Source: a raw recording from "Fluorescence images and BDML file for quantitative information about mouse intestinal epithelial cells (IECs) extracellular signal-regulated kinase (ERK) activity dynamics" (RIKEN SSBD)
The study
ERK activity was imaged in mouse small-intestinal epithelium, in a living mouse and in organoids, with the nuclear FRET sensor EKAREV-NLS. Organoids were filmed for a 5-frame baseline, then for 30 frames after TPA, EGF or a kinase inhibitor. Only part of the study is available.

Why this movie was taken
It is the baseline before an ErbB2 inhibitor; no drug is added in this movie. The organoid is in Matrigel with EGF/Noggin/R-spondin medium. Two-photon imaging (840 nm), 5 frames, 60 s apart, 0 to 4.0 min; 0.636 µm/pixel. Left, grey: sensor brightness (CFP+FRET), showing nuclei. Middle: FRET/CFP ratio, blue (0.99, lower ERK activity) through cyan, green and yellow to red (1.53, higher), dimmed by brightness; colours are not comparable between movies. Top row: maximum projection of 23 planes 4 µm apart (ratio from the brightest plane); bottom row: plane 10 alone. Bottom right: transmitted light; top right is empty. Images are background-subtracted and lightly smoothed; drift is not corrected. Channel order is inferred. Colour outside nuclei does not report ERK.

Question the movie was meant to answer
Before any drug, what is the ERK sensor ratio in the organoid's nuclei, and does it differ between nuclei or change from minute to minute?

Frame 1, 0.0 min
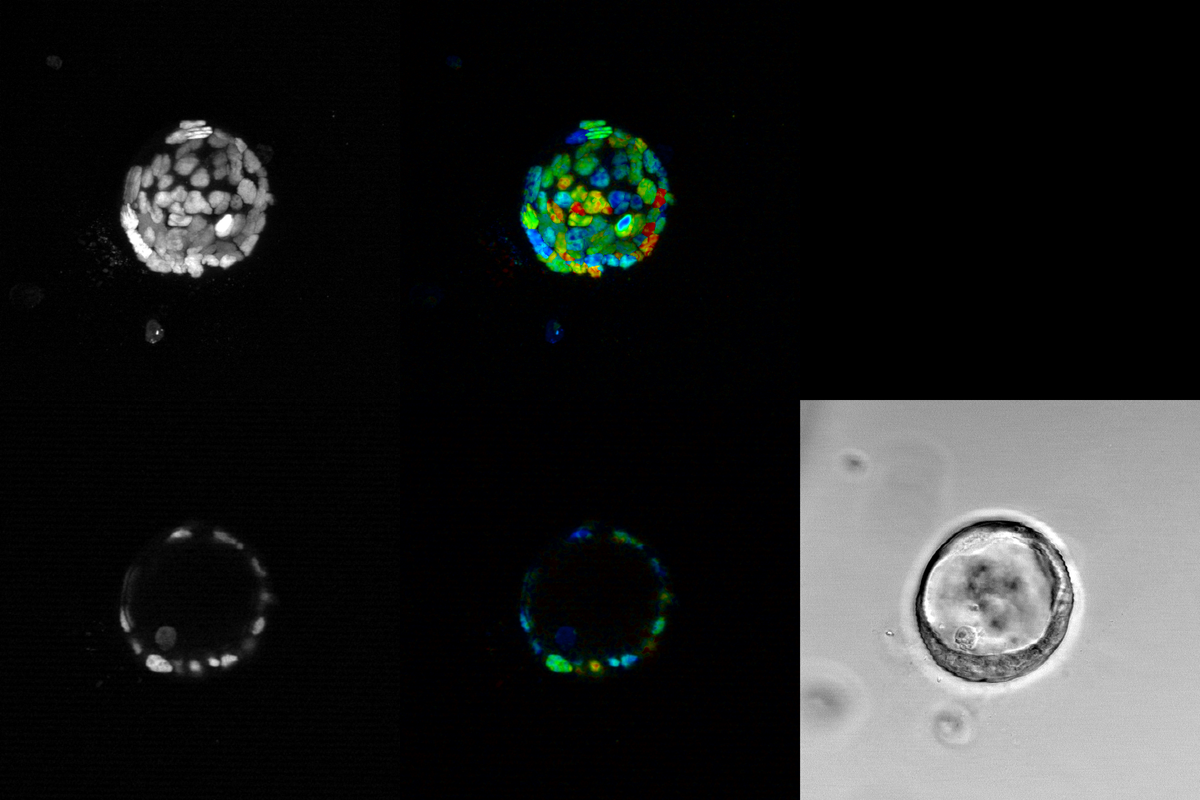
This is a small intestinal organoid at the cyst stage: a single sheet of epithelial cells closed around a lumen, about 100 µm across, with no crypt buds visible. The single plane shows this as one ring of nuclei around a nearly empty centre, with a wall about 18 µm thick on one side and 8 µm on the other. In such organoids apical surfaces normally face the lumen and basal surfaces the Matrigel. EGF in the medium acts through EGFR, which can pair with ErbB2, to drive Ras, Raf, MEK and ERK. When ERK phosphorylates EKAREV-NLS, the FRET/CFP ratio rises. These frames set the resting level against which ErbB2 inhibition will be judged.

ERK activity already differs strongly from cell to cell. High-ratio nuclei, some clustered, lie among low-ratio ones, though the projection may place cells from opposite walls side by side. Sensor brightness does not predict ratio across the tissue, so expression alone probably does not explain the mosaic. It could reflect cell identity or ERK pulses caught at different phases; one frame cannot separate these. One very bright nucleus, about 14 by 9 µm, is no smaller than many neighbours, so nothing in its size suggests condensation; its low-ratio core sits where brightness clips, so its ratio is unreliable. A rounded cell inside the lumen, dim and low in ratio, was probably shed from the epithelium.

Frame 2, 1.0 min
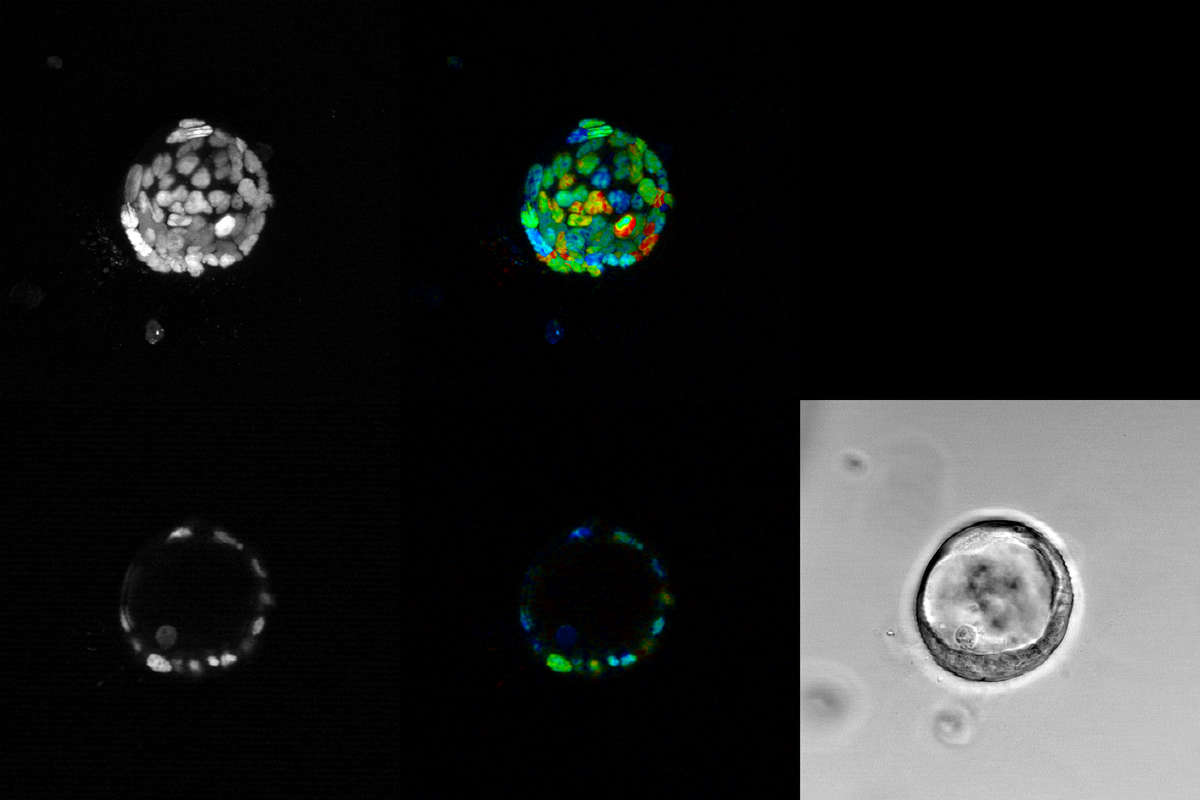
The organoid keeps most of its ERK mosaic over this minute. The central group of high-ratio nuclei, its low-ratio neighbours and the high-ratio patch along the thicker wall all remain, so the cell-to-cell differences are not just frame-to-frame noise. A minute's persistence still fits either stable cell states or slow pulses; in other epithelia, ERK pulses typically last many minutes.

Some nuclei do shift. Several along the thicker wall fall from high to intermediate ratio, including one in the single plane, where changes in which plane is brightest cannot be responsible. A few low-ratio nuclei on the opposite side rise slightly. These could be real changes in the balance of ERK and phosphatase activity, but small focus shifts or noise could also cause them.

The very bright nucleus shows a higher ratio around a lower-ratio core. That core may reflect detector saturation, so I would not call this ERK activation. The wall, lumen and presumed shed cell are unchanged.

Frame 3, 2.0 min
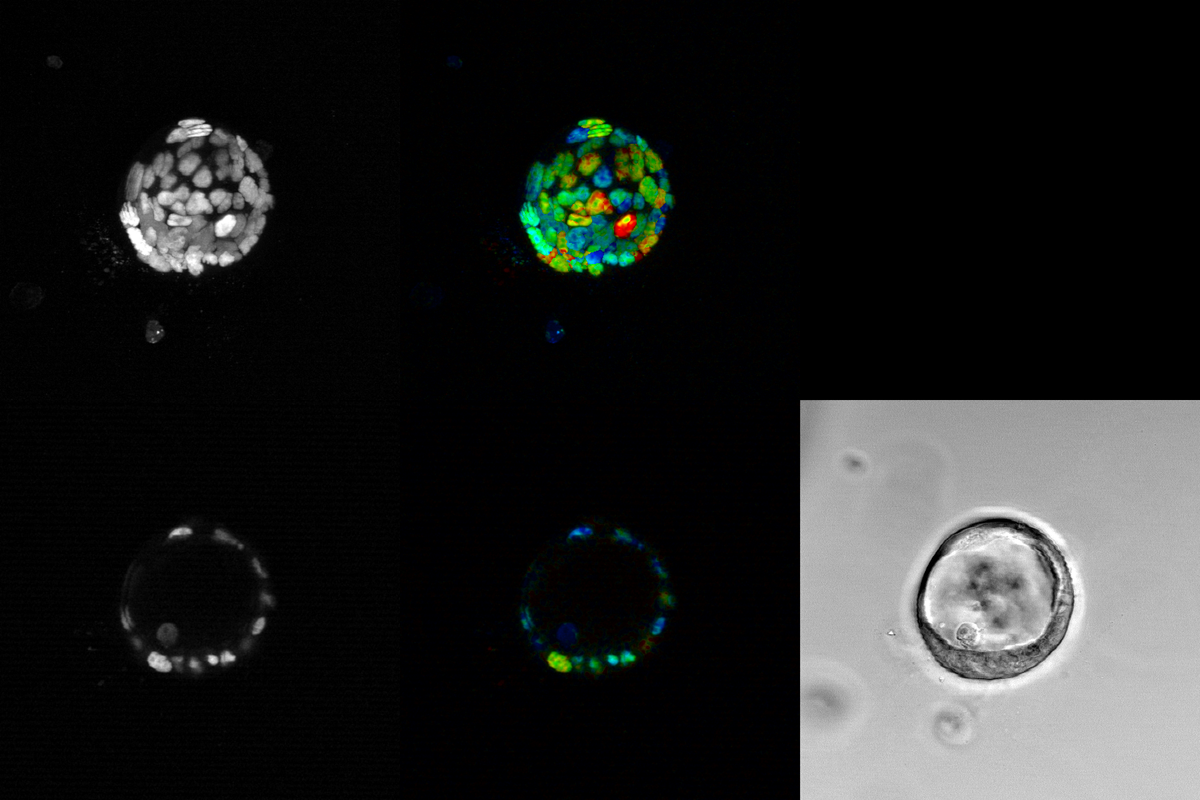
The organoid's ERK mosaic begins to reshuffle this minute. The middle of the central cluster stays high beside low-ratio neighbours, but two groups in the upper epithelium climb sharply: an adjoining pair goes from about 1.17 to 1.38 and another nucleus from 1.25 to 1.38, while the nucleus between them stays near 1.08. These nuclei hardly change in brightness and continue smaller rises seen a minute earlier, which fits ERK switching on in individual cells better than random noise. A slow focus drift is still possible.

In the projection about twice as many nuclei rise as fall, including those on the side opposite the thick wall's high-ratio patch, which itself keeps softening; a nucleus beside the central cluster also falls. In the single plane, rises and falls are balanced: the large nucleus in the thicker wall rises, while a small neighbour and one on the side wall fall. The tissue therefore leans towards activation in places, without an organoid-wide surge.

The very bright nucleus now reads high almost throughout. Its lower-ratio core has shrunk together with its clipped area, which favours saturation over ERK activation. The epithelium, lumen and presumed shed cell are essentially unchanged.

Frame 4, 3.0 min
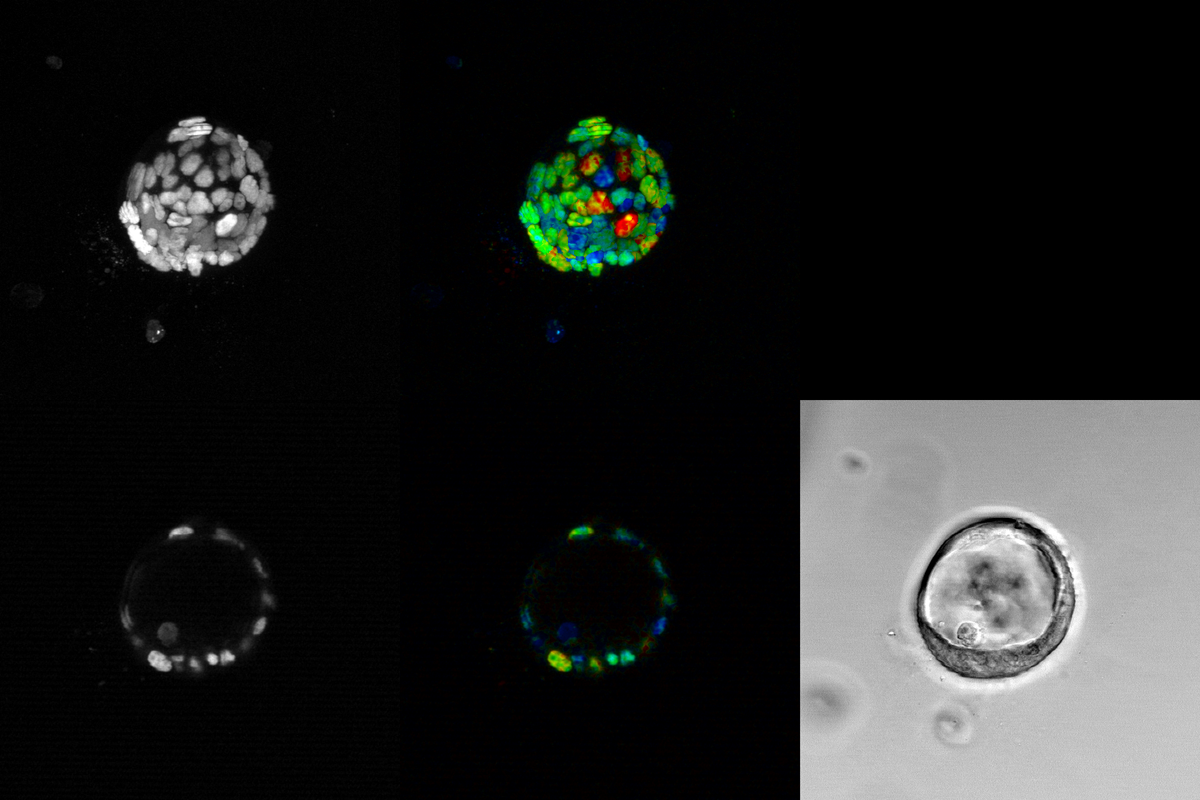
The organoid's nuclei split about evenly between rises and falls this minute, so the earlier upward lean does not spread through the tissue. The two upper groups, already rising, climb more slowly to about 1.47 and 1.42, and nuclei along the side opposite the high-ratio patch continue their rise. In the single plane, a nucleus in the thin upper wall jumps from low to intermediate, 1.06 to 1.24, at nearly unchanged brightness, so a switch in the brightest plane cannot explain it; a nucleus at the same place in the projection rises too. A small thick-wall nucleus also rises.

Other cells move the opposite way: several nuclei below the central cluster fall, while low-ratio nuclei beside it stay low and its middle stays high. Local EGFR-family signalling could raise ERK in some cells first; in cultured rat kidney epithelium, ERK activity passes to neighbours through shed EGF-family ligands (PMC6387119). One interval cannot separate this from independent pulses or focus shifts. The presumed shed cell stays low, though the bottom of the scale would hide a small offset. The epithelium and lumen keep their form, so no visible contraction or swelling accompanies the change.

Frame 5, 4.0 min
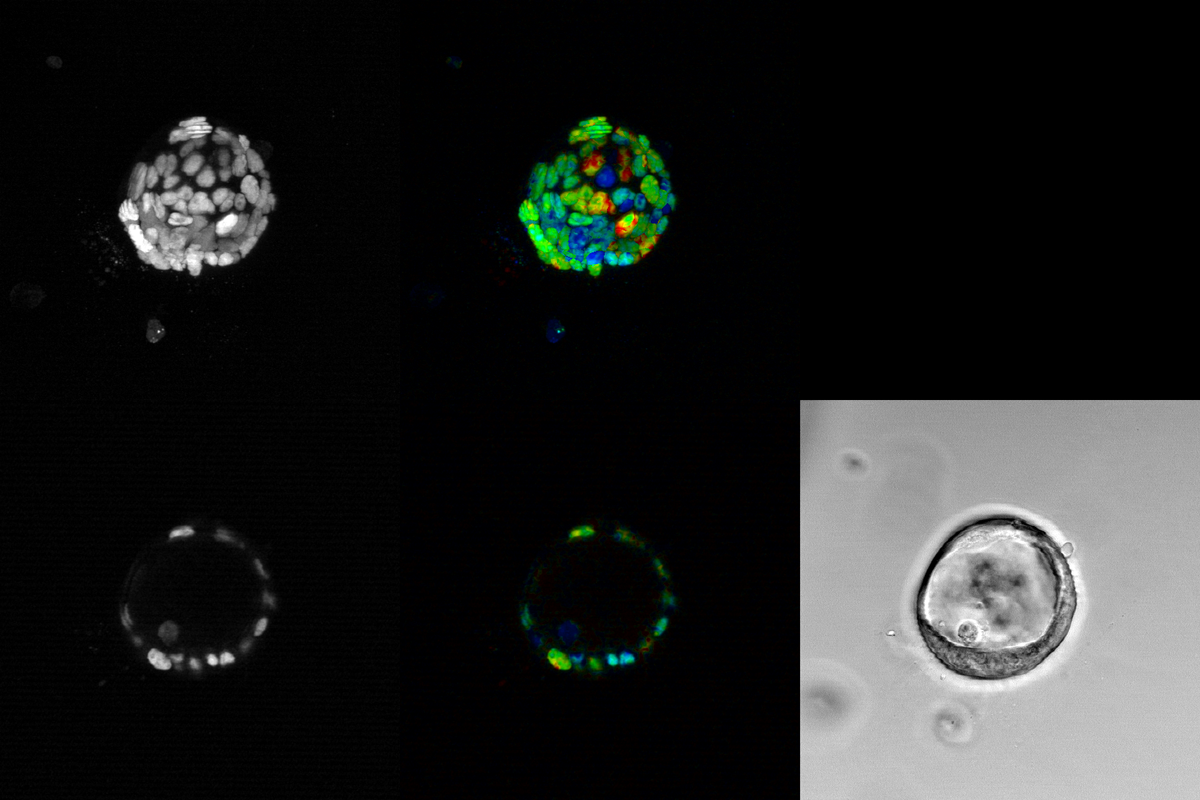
The organoid ends the baseline with a substantially rearranged ERK mosaic. Each minute resembles the one before, but nuclei's ratios now correlate only weakly, about 0.3, with those at the start, even though the spread between cells is unchanged. The middle of the central cluster and the two upper groups are high, and the nucleus between those groups is lower still; only some differences have therefore lasted all four minutes. Gradual change in many cells fits slow, unsynchronised ERK pulses better than a wholly fixed pattern, although focus drift may contribute.

This minute, falls outnumber rises in the projection, including nuclei beside and below the central cluster. In the single plane, several thin-wall nuclei rise, including one on the side wall that was low, while small thick-wall nuclei fall. The bright nucleus's lower-ratio core has returned as its clipped area grew, again favouring an unreliable reading.

A round body, 8 to 10 µm wide, appears in transmitted light at the outer, presumably basal, surface. A dim object with floor-level ratio has lain there in the projection since the start, and a trace of its signal now reaches the single plane. The body could be a bleb from a loose, perhaps dying cell, or that object coming into focus. The epithelium, lumen and low-ratio presumed shed cell are otherwise unchanged.

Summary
This small intestinal organoid is a cyst about 100 µm across: one epithelial sheet, thicker on one side, closed around a lumen. EGF in the medium can activate EGFR, alone or paired with ErbB2, and so drive Ras, Raf, MEK and ERK. Phosphatases oppose this, and the nuclear sensor reports the balance.

At 0 min, high- and low-ratio nuclei already lie side by side. The middle of the central cluster stays high through 4.0 min, beside neighbours that stay low. Around it the pattern is gradually rearranged. Two upper groups rise sharply between 1.0 and 2.0 min, are high by 3.0 min and remain so at 4.0 min. Nuclei on the side opposite the thick wall's high-ratio patch rise up to 3.0 min, that patch softens between 1.0 and 3.0 min, and nuclei beside and below the central cluster fall. The average moves by only about 0.03 in the projection and 0.05 in the single plane, so no organoid-wide surge or decline occurs, and the epithelium and lumen barely change in form. The resting tissue therefore holds a nearly steady average while individual cells change in different directions.

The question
The movie answers partly. Before any drug, nuclear averages run from about 1.02 to 1.46 at the start, with a median near 1.2, but values read from colour are approximate. Nuclei clearly differ: all five frames show the mosaic, and the single plane shows it without projecting opposite walls together. They also change: adjacent minutes correlate at about 0.8 to 0.9 in the projection, but the first and last at only about 0.3. About half of the projected nuclei vary by 0.1 or more, and changes tend to continue in one direction, unlike random noise. The best single-plane example is the thin upper-wall nucleus, low at 0–2.0 min and higher at 3.0 and 4.0 min; its brightness changed little at the step, though it rose over the whole movie. By the same measure an EGF-starved, ErbB2-inhibited organoid in this dataset kept its pattern (0.94), while untreated organoids ranged from stable to more changeable than this one. Slow focus drift could still contribute. Five frames cannot show whole pulses, which last 20–30 min in mammary epithelial cells in low EGF (PMC6387119), and without the inhibitor the movie cannot show dependence on ErbB2.

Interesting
First, two upper groups of nuclei rise within about two minutes and stay high, at steady brightness, while a nucleus between them stays low and even falls slightly. This could reflect pulses in individual cells, different receptor levels, or phosphatase activity, which in intestinal organoids differs with cell type (DUSPs are candidates, PMC6606648). I am fairly confident of the contrast, but not of its cause. Tracking these cells in 3D for an hour, then staining for cell-type markers and EGFR/ErbB2, would test it.

Second, the presumed shed cell in the lumen stays at the bottom of the ratio scale throughout. Loss of epithelial contact or viability might end ERK signalling, but debris outside the organoid reads the same floor, so autofluorescence or weak sensor signal could give this value without reporting ERK. I am confident of the low reading, not of low ERK. A viability dye and a phosphorylation-dead sensor would help.

Third, one wall is persistently thicker, about 18 against 8 µm. It could be an early, crypt-like region, or simply a result of tilt or unequal stretching. I am confident of the asymmetry in this plane, but crypt identity is a guess. Lgr5 and lysozyme staining, with longer imaging for budding, would test it.

